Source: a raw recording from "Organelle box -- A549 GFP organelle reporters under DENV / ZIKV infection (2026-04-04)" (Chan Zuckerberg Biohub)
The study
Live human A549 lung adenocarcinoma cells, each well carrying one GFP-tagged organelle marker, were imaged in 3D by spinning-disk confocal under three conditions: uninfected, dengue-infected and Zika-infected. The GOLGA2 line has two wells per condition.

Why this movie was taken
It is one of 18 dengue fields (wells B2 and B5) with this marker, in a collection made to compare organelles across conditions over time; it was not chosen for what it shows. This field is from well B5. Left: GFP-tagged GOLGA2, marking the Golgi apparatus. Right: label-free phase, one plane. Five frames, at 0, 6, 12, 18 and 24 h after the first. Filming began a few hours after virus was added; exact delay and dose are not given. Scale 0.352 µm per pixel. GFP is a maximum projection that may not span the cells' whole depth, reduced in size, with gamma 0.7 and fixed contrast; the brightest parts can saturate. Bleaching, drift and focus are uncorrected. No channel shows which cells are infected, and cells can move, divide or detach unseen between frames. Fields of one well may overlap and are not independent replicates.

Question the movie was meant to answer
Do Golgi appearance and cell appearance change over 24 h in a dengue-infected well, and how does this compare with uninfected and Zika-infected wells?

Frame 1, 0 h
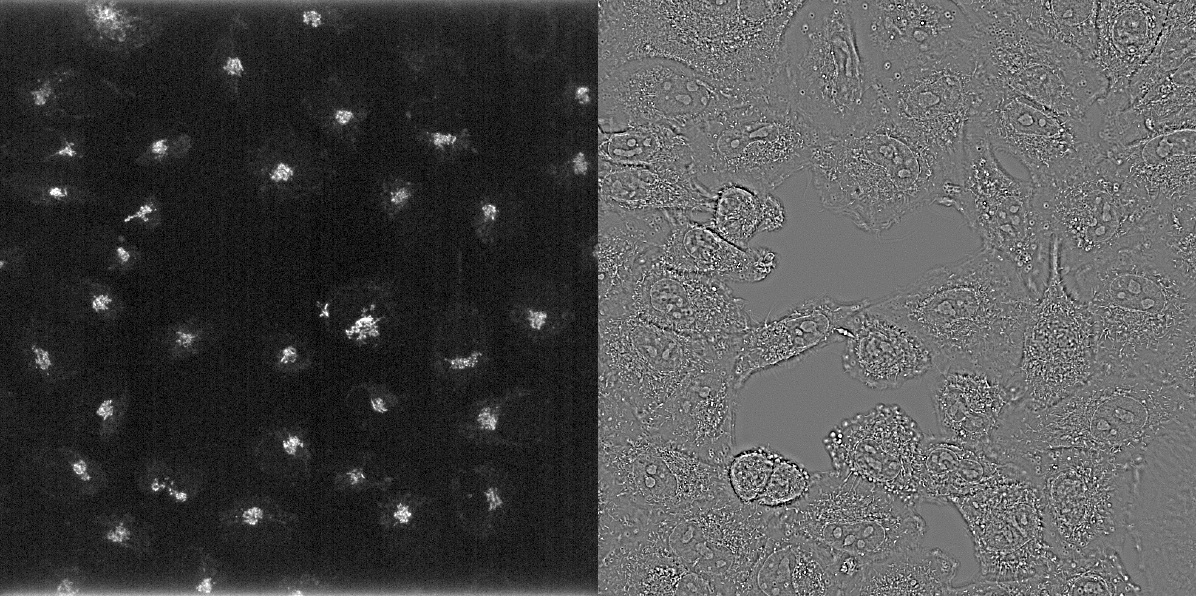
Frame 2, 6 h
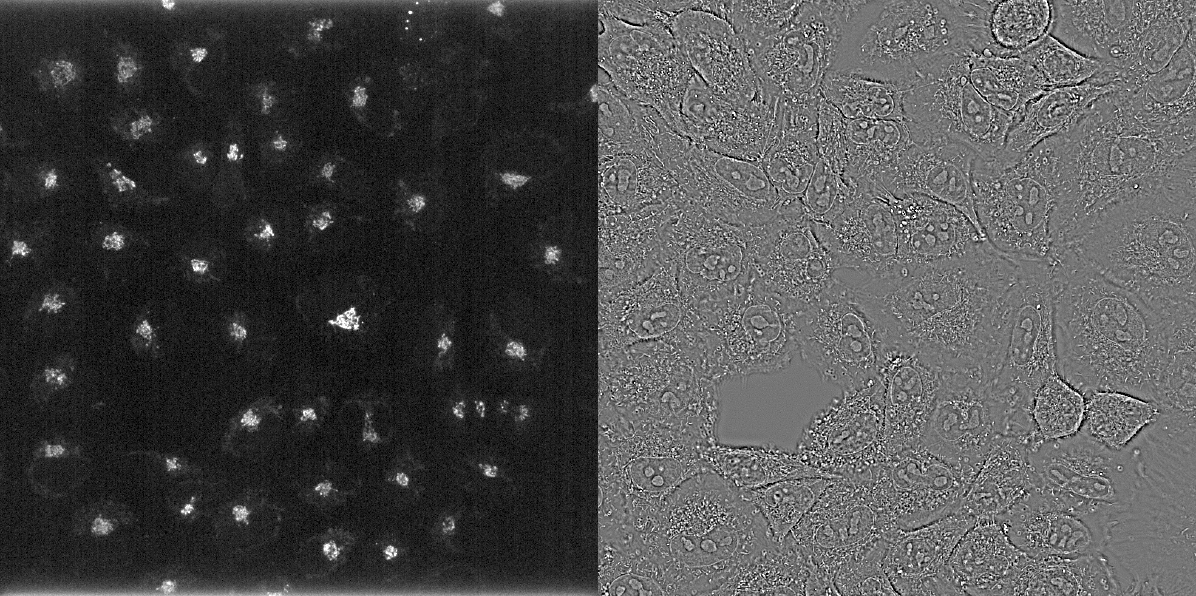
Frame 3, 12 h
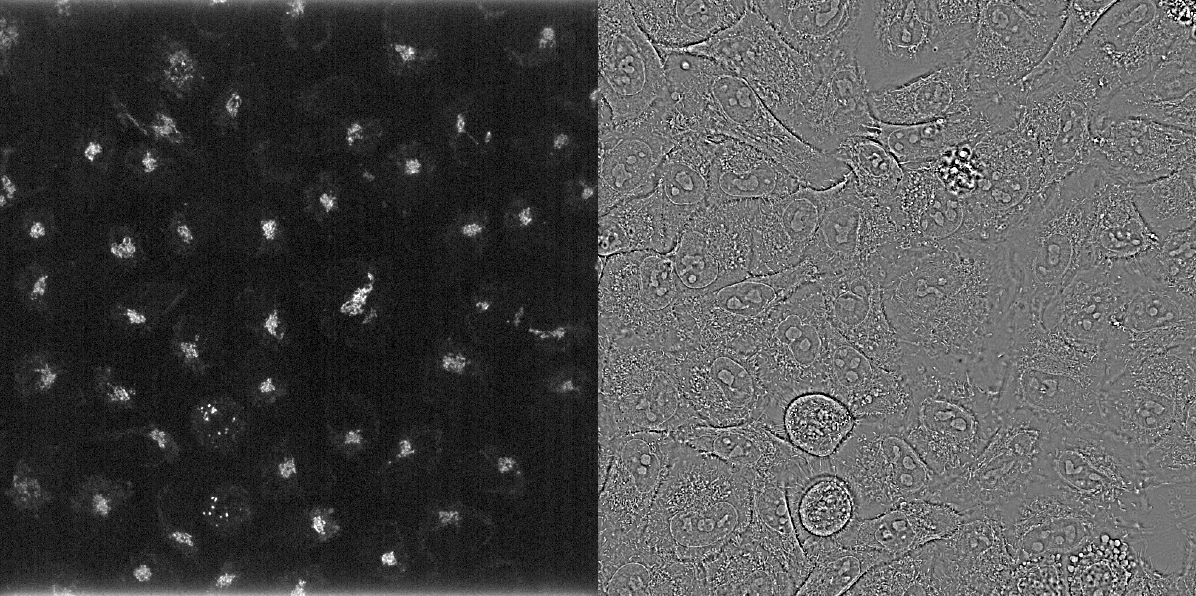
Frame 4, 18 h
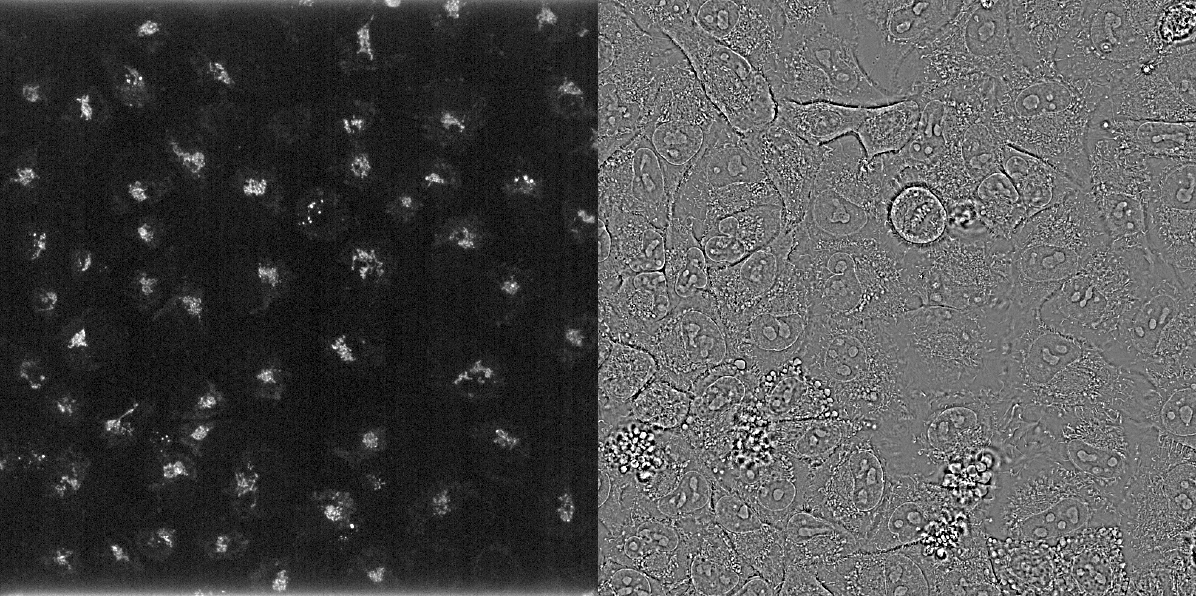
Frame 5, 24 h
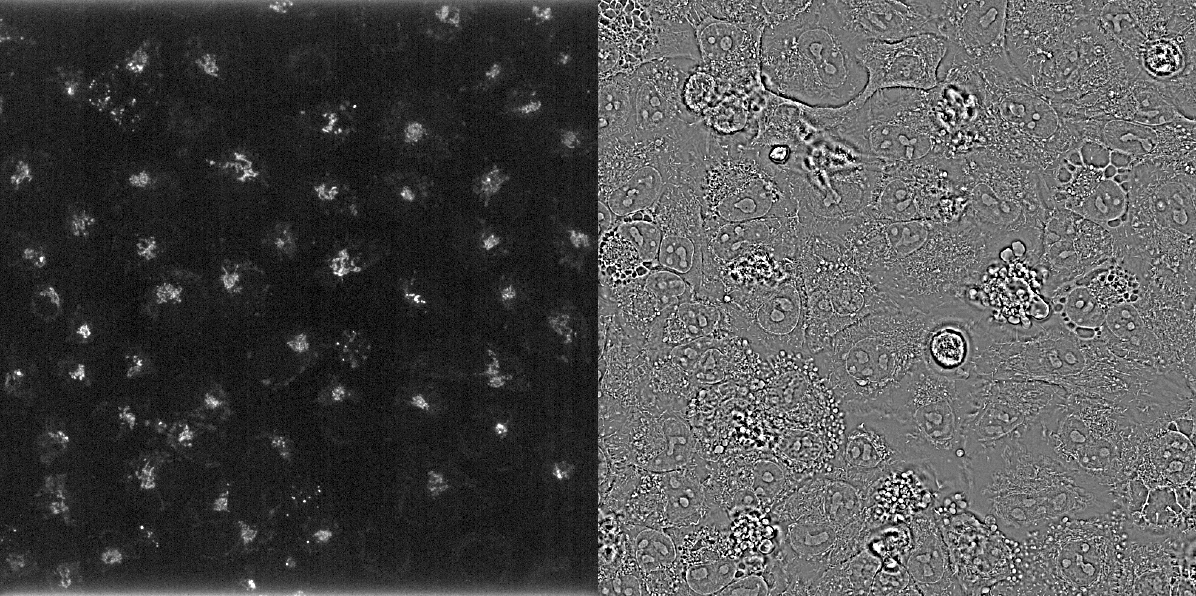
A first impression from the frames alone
Interphase Golgi ribbons loosen by 18 h in attached cells that are not visibly dying or dividing. Seen: compact GOLGA2 knots at 0 to 12 h give way to open, beaded or ring-like ribbons that stay beside the nucleus. My notes measured about 20% loose at 12 h, 42% at 18 h and about half at 24 h, against 5 to 10% at 24 h in two uninfected fields. Known: dengue or NS1 disperses GM130 in other lines (PMC8648732). Inference: stacks become partly unlinked while centrosomal gathering persists, which is unlike the full dispersal seen in mitosis here. The change precedes obvious vacuolation, so it may be an early cell response. One Zika field also loosened at 18 h, so it may not be dengue-specific.

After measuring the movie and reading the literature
Golgi loosens in cells from dengue-exposed wells
After 18 hours of filming, 26 of 54 Golgi in quiet-looking areas of two dengue-exposed fields had opened into a looser, gappier cluster, against 5 of 53 in two uninfected fields; Zika-exposed fields changed less consistently, and which cells were infected is unknown.

What cannot be tested comes first. No channel shows infection, cell cycle, centrosomes, microtubules or ribbon continuity, and there is one field per well from two wells per condition. So cause and mechanism are inferred.

What is seen: the Golgi of A549 cells is normally a compact knot beside the nucleus. In this dengue-well field many knots open into gapped, beaded clusters by 18 h. Loose Golgi were 10, 14, 33, 53 and 57% at the five times. In phase-quiet surroundings the counts were 1/26, 5/38, 7/35, 12/26 and 10/18. At 18 h the two dengue fields together give 26/54, against 5/53 in two uninfected fields. The 12 h value is no higher than uninfected B4 (6/24), so the change is secure at 18-24 h, not earlier. One sparse uninfected field began loose (5/9 at 0 h) and then became compact.

Imaging: dimming simulations raised looseness by at most 6 points and blur never raised it at 6 or 12 h. A density-matched uninfected field stays compact. Frames are single time points, so averaging is not involved. The maximum projection may not span the cell, and without z-stacks I cannot exclude that cell height or flattening alters apparent gaps; both dengue wells agreeing against both controls makes this unlikely as the whole cause.

Zika is mixed. All-object scores rise in both fields (42-56%), but phase-quiet cells are loose clearly only in B3 at 18 h (13/22), not B6 (1/9), and 6 versus 24 h differences are not significant.

Is it sickness? At 18 h dengue looseness does not track phase texture, and the quietest cells are loose in 5/8 and 6/10, versus 0/26 uninfected. But at 24 h the main field does show a link (rho -0.34, p=0.01), the quietest-cell count there is 0/4, and vacuolation rises in the same frames. Loosening preceding vacuolation is therefore not shown.

The best explanation is virus-associated Golgi remodelling. The nearest paper, PMC8648732, shows dengue and Zika dispersing GM130 at 48 h in Vero, BHK-21 and mosquito cells. Zika does similarly in SNB19 (PMC8699624) and Huh7 (PMC7925091), and influenza leaves a fragmented juxtanuclear Golgi in A549 (PMC11627363). New here are the cell line for dengue, live timing and mild form; the published GOLGA2 induction has no visible counterpart. Bystander signalling remains open. The archive has no paper.

Verdict: a real change in dengue-exposed wells, a new case of a known kind. Viral-antigen co-staining at 12-18 h with centrosome, trans-Golgi and cell-cycle markers, scored blind by well, would decide.

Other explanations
1) Early death or general sickness, about 18%. For: blebbed/vacuolated area rises alongside (main 0.4, 1.9, 4.7% at 12, 18, 24 h). Looseness tracks local phase texture in main at 24 h (rho -0.34, p=0.01), ZIKV B3 at 24 h (-0.35, p=0.04), ZIKV B6 at 24 h (-0.71), and also uninfected B1 at 18 h (-0.73), so texture and looseness can be linked without virus. Against: at 18 h no texture relation in dengue (rho -0.19 p=0.19; 0.04 p=0.82); in main no relation to distance from blebbed bodies (p=0.23 at 18 h, 0.60 at 24 h); 49% of 37 Golgi >20 um away are loose at 18 h (33% of 15 at 24 h) vs 12% of 40 in uninfected B4; phase-quietest cells at 18 h 5/8 and 6/10 vs uninfected 0/26.
2) Bystander response to interferon or secreted NS1, about 10%. For: no neighbour clustering (r -0.25, -0.16), though high infection gives the same. No test possible.
3) Well, inoculum or medium effect unrelated to replication, about 5%. Against: the pooled early loose fraction is not raised (17 vs 19%), though that control is inflated by B1 at 0 h.
4) Imaging/projection (bleaching, focus, density, cell height), about 2%. Dimming and blur do not create it; depth truncation and cell flattening cannot be tested.
5) G2 unlinking or arrest: possible contributor, untested.

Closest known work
NEAREST: PMC8648732 (opened). DENV and ZIKV, GM130 expansion/dispersal as Golgi stress response in Vero, BHK-21 and C6/36 at 48 hpi; NS1 alone suffices in Vero/BHK-21. Same: marker protein, both viruses, Golgi opening. Differs: fixed cells, no A549, fuzzy whole-cytoplasm pattern. Left as new: live timing in A549 dengue wells, and a milder juxtanuclear form in quiet-looking cells.
PMC8699624 (opened): ZIKV in SNB19, contiguous GM130 Golgi becomes more dispersed with the viroplasm at 24 h. Differs: Zika, fixed, other line.
PMC7925091 (opened): ZIKV fragments Golgi strongly in Huh7 (48 h), non-significantly in U937 macrophages. Differs: no dengue.
PMC11627363 (opened): avian influenza in A549, fragmented GM130 juxtaposed to nucleus from 24 h. Same line and similar form; other virus.
Found by search, not opened: PMC12208438 (SARS-CoV-2), PMC4178721 (rhinovirus).

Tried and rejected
- Absolute threshold: depends on brightness; relative threshold used instead.
- Area and radius: no area gain in main; radius gain small and partly reversed at 24 h in main.
- Spatial clustering: none.
- 'Loosening precedes vacuolation': rejected as shown at population level. Vacuolated cells are present at 12 h and rise with it, and 12 h looseness is not above uninfected B4.
- 'Zika repeats fully': rejected; ZIKV B6 phase-quiet 1/9 and 1/7.
- Claim from my first draft that dimming raised looseness at most 0.14 to 0.18: corrected to 0.16 to 0.22.
- Claim from my first draft that looseness is gradual from 12 h: withdrawn.
- Cell tracking: not attempted over 6 h gaps.
- Phase window (21 um) can mix neighbours; the phase-quiet filter keeps only 18 of 51 objects in main at 24 h.

